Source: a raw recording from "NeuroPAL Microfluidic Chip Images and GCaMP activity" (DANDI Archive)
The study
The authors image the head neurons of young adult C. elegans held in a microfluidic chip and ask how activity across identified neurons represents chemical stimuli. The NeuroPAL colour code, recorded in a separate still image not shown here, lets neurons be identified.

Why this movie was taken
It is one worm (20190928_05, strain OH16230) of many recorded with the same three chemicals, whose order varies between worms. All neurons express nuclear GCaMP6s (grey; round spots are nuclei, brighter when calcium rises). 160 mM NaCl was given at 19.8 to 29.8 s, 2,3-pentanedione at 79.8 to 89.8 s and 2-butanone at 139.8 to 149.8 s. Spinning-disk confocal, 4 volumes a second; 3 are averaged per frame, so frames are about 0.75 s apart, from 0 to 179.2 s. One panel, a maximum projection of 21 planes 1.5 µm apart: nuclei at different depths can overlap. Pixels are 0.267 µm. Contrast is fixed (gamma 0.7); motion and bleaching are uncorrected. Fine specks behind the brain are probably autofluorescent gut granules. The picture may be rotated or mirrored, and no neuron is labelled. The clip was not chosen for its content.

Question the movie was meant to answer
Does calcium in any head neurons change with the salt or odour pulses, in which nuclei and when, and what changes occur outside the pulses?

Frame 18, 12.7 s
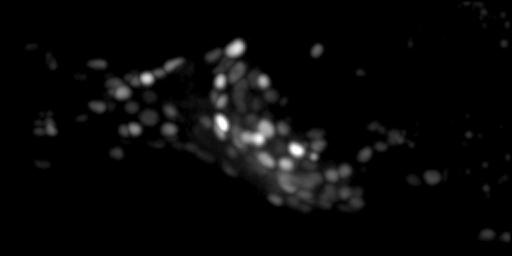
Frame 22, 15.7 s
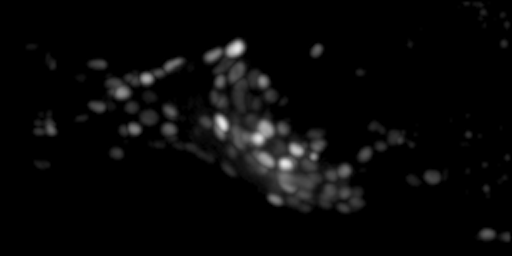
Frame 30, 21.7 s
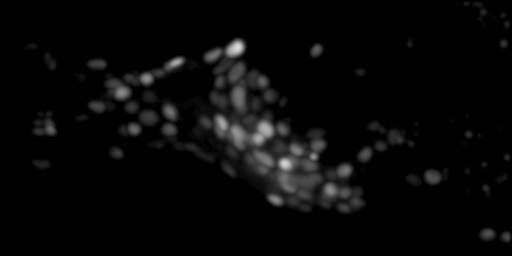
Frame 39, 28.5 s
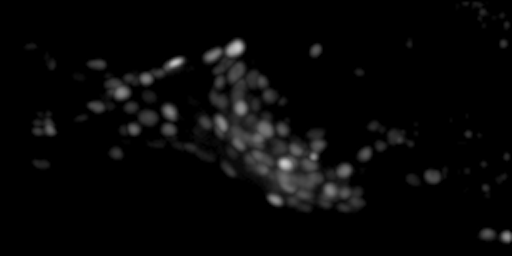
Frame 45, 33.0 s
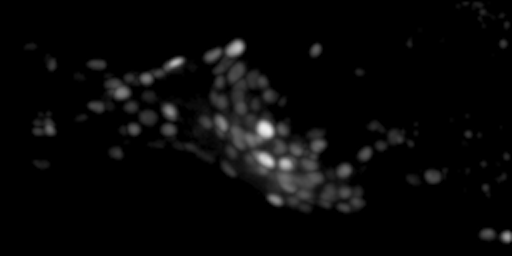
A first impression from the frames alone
Two neurons that fire together during group-B activity appear to alternate during group-A activity. The contact sheets show joint rises near 12.7 s (at the switch), 66-69 s and 104-108 s. Late in the movie, with group A on, they take turns: the second is bright at 156-158 s, the first at 163.5 s, the second is up again near 167-174 s, and the first at 178.5 s while the second is low. If real, their relation changes sign with network state, as a gated cross-inhibition or a head-bending antagonist pair could do. The second also rose alone late in pentanedione (85-90 s), so the rule is not strict. That head-bending neurons such as SMDD/SMDV can alternate is established; assigning that here is a guess.

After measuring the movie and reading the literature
Two worm neurons fire together in one state
In one worm, two neighbouring head neurons fired together in 3 of 3 bursts of the first neuron at or after the end of one brain-wide activity state, but in only 1 of 5 during that state, which is too few events to show that they take turns.

What fails comes first. The claim that two neurons take turns during group A is not statistically supported (p=0.08-0.38; overlap equals independence), and the pair was found again in none of five other movies. What remains is a loss of co-firing in one worm.

The brain moves between two slow, opposed patterns. Group A is on until 10.5 s, off for nearly two minutes, and on again from 128 s. Two small nuclei beside the nerve ring, N1 and N2, show faster bursts. N2 was up in 3 of 3 N1 bursts at or after group-A offset, but in 1 of 5 during group A. That exception is at group-A onset. N2 also fires alone late in pentanedione.

The correlation falls from +0.52 to -0.23, a change with p=0.02 that survives other windows and detrending. By event count it is weaker, p=0.07-0.14. Shifting N2's region 2-3 px gives p=0.07-0.11, and removing its touching neighbour halves the off-state correlation to 0.28. The pair was chosen after viewing, without correction for 253 pairs.

Could the imaging have made it? Projection overlap matters most: N2 touches a neighbour that goes with N1, which can inflate their positive correlation and, in group A, would hide rather than create separation. Difference images show N2's own spot brightening in the main joint events, so overlap alone does not explain them. A nucleus hidden at another depth cannot be excluded without planes. Averaging to 0.75 s is short beside bursts lasting several seconds, but hides fine timing. Excerpting matters: about 62 s of group A, cut at both ends, leaves few events and truncates the last N1 burst.

The first reader suggested cross-inhibition or an SMDD/SMDV-like antagonist pair. The nearest paper opened, PMC7014571, argues against that: such neurons alternate in the forward state and are mutually exclusive at every AVA fall, whereas this pair fires together at the group-A fall. A simpler account is shared input in one state and separate partners in the other: in group A, N2 goes with a nucleus at (230,152) while N1 opposes it. That account, the identities, and group A as reversal are untested inference. A second worm in which matching N1 and N3 rise at group-A offsets helps only with N1's role.

State-dependent switching of head motor neurons is known, so this is at most a new unlabelled case. The deciding test is NeuroPAL identification and per-plane correlation by state across many worms. The source paper could not be opened.

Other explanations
1. Chance separation of two loosely coupled neurons in a short group-A window. FOR: Fisher p=0.07-0.14; group-A overlap equals independence; both rise at about 130 s; the pair was picked after viewing. AGAINST: correlation difference p=0.02 or less across windows; the opening group-A stretch also separates them. Probability 0.33.

2. State-gated cross-inhibition, or an SMDD/SMDV head-bending pair (first reader). FOR: N1 rises as N2 falls at 162-165 s and the reverse follows. AGAINST: alternation not significant; PMC7014571 reports SMDD and SMDV rises mutually exclusive at 100% of AVA falls and antagonism in the forward state, whereas this pair fires together at the group-A fall. If group A were the forward state, off-state co-firing would still be unexplained. Needs ablation, not possible here. Probability 0.12.

3. Odour after-effect: late separation starts about 4 s after butanone ends; N2 also rises late in pentanedione. AGAINST: they also separate at 0-7 s, before any pulse. Probability 0.05.

4. Imaging artefact. See the report for projection, averaging and excerpting. Probability 0.05.

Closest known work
Nearest: PMC7014571 (opened, passages), Nested Neuronal Dynamics, 2020.
SAME: fast head motor neuron activity nested in slow forward/reverse states in immobilised worms; SMD activity and function switch with state; SMD peaks at reversal ends.
DIFFERS: its SMDD/SMDV pair alternates in the forward state and is mutually exclusive at AVA falls; here the pair co-fires at the group-A fall and in the off state.
LEFT AS NEW: one unlabelled pair in one worm whose co-firing is lost during group A.

PMC13661047 (opened, passages), eLife 2026. SAME: NeuroPAL-GCaMP6s in a chip, slow AVA/RME and faster anticorrelated SMDD/SMDV. DIFFERS: the passages read show no change of pair sign with state.

PMC12768384 (opened, passages): premotor model; no such pair in the passages read.

PMC6010301 (abstract only): SMDD proprioception in head steering.

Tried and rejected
- Bleed-through or one nucleus moving: not supported by difference images.
- Significant alternation: not found. Lagged correlation swings rest on about two N1 events.
- Base rate in this movie: 11 of 253 active pairs met r>0.6 off and r<-0.3 on; the other ten involve one slow group-A nucleus at (258,139). After detrending, N1-N2 is the only one. With group-A activity regressed out, N1-N2 is +0.58 and -0.23 and misses that screen's cut; its ten hits all involve overlapping group-A nuclei.
- ROI shift and neighbour removal: both weaken the result.
- Replication by position: N1 matched in other3 only, N2 in none.
- Not possible here: NeuroPAL identity, per-plane traces, more worms with a matched pair, ablation.

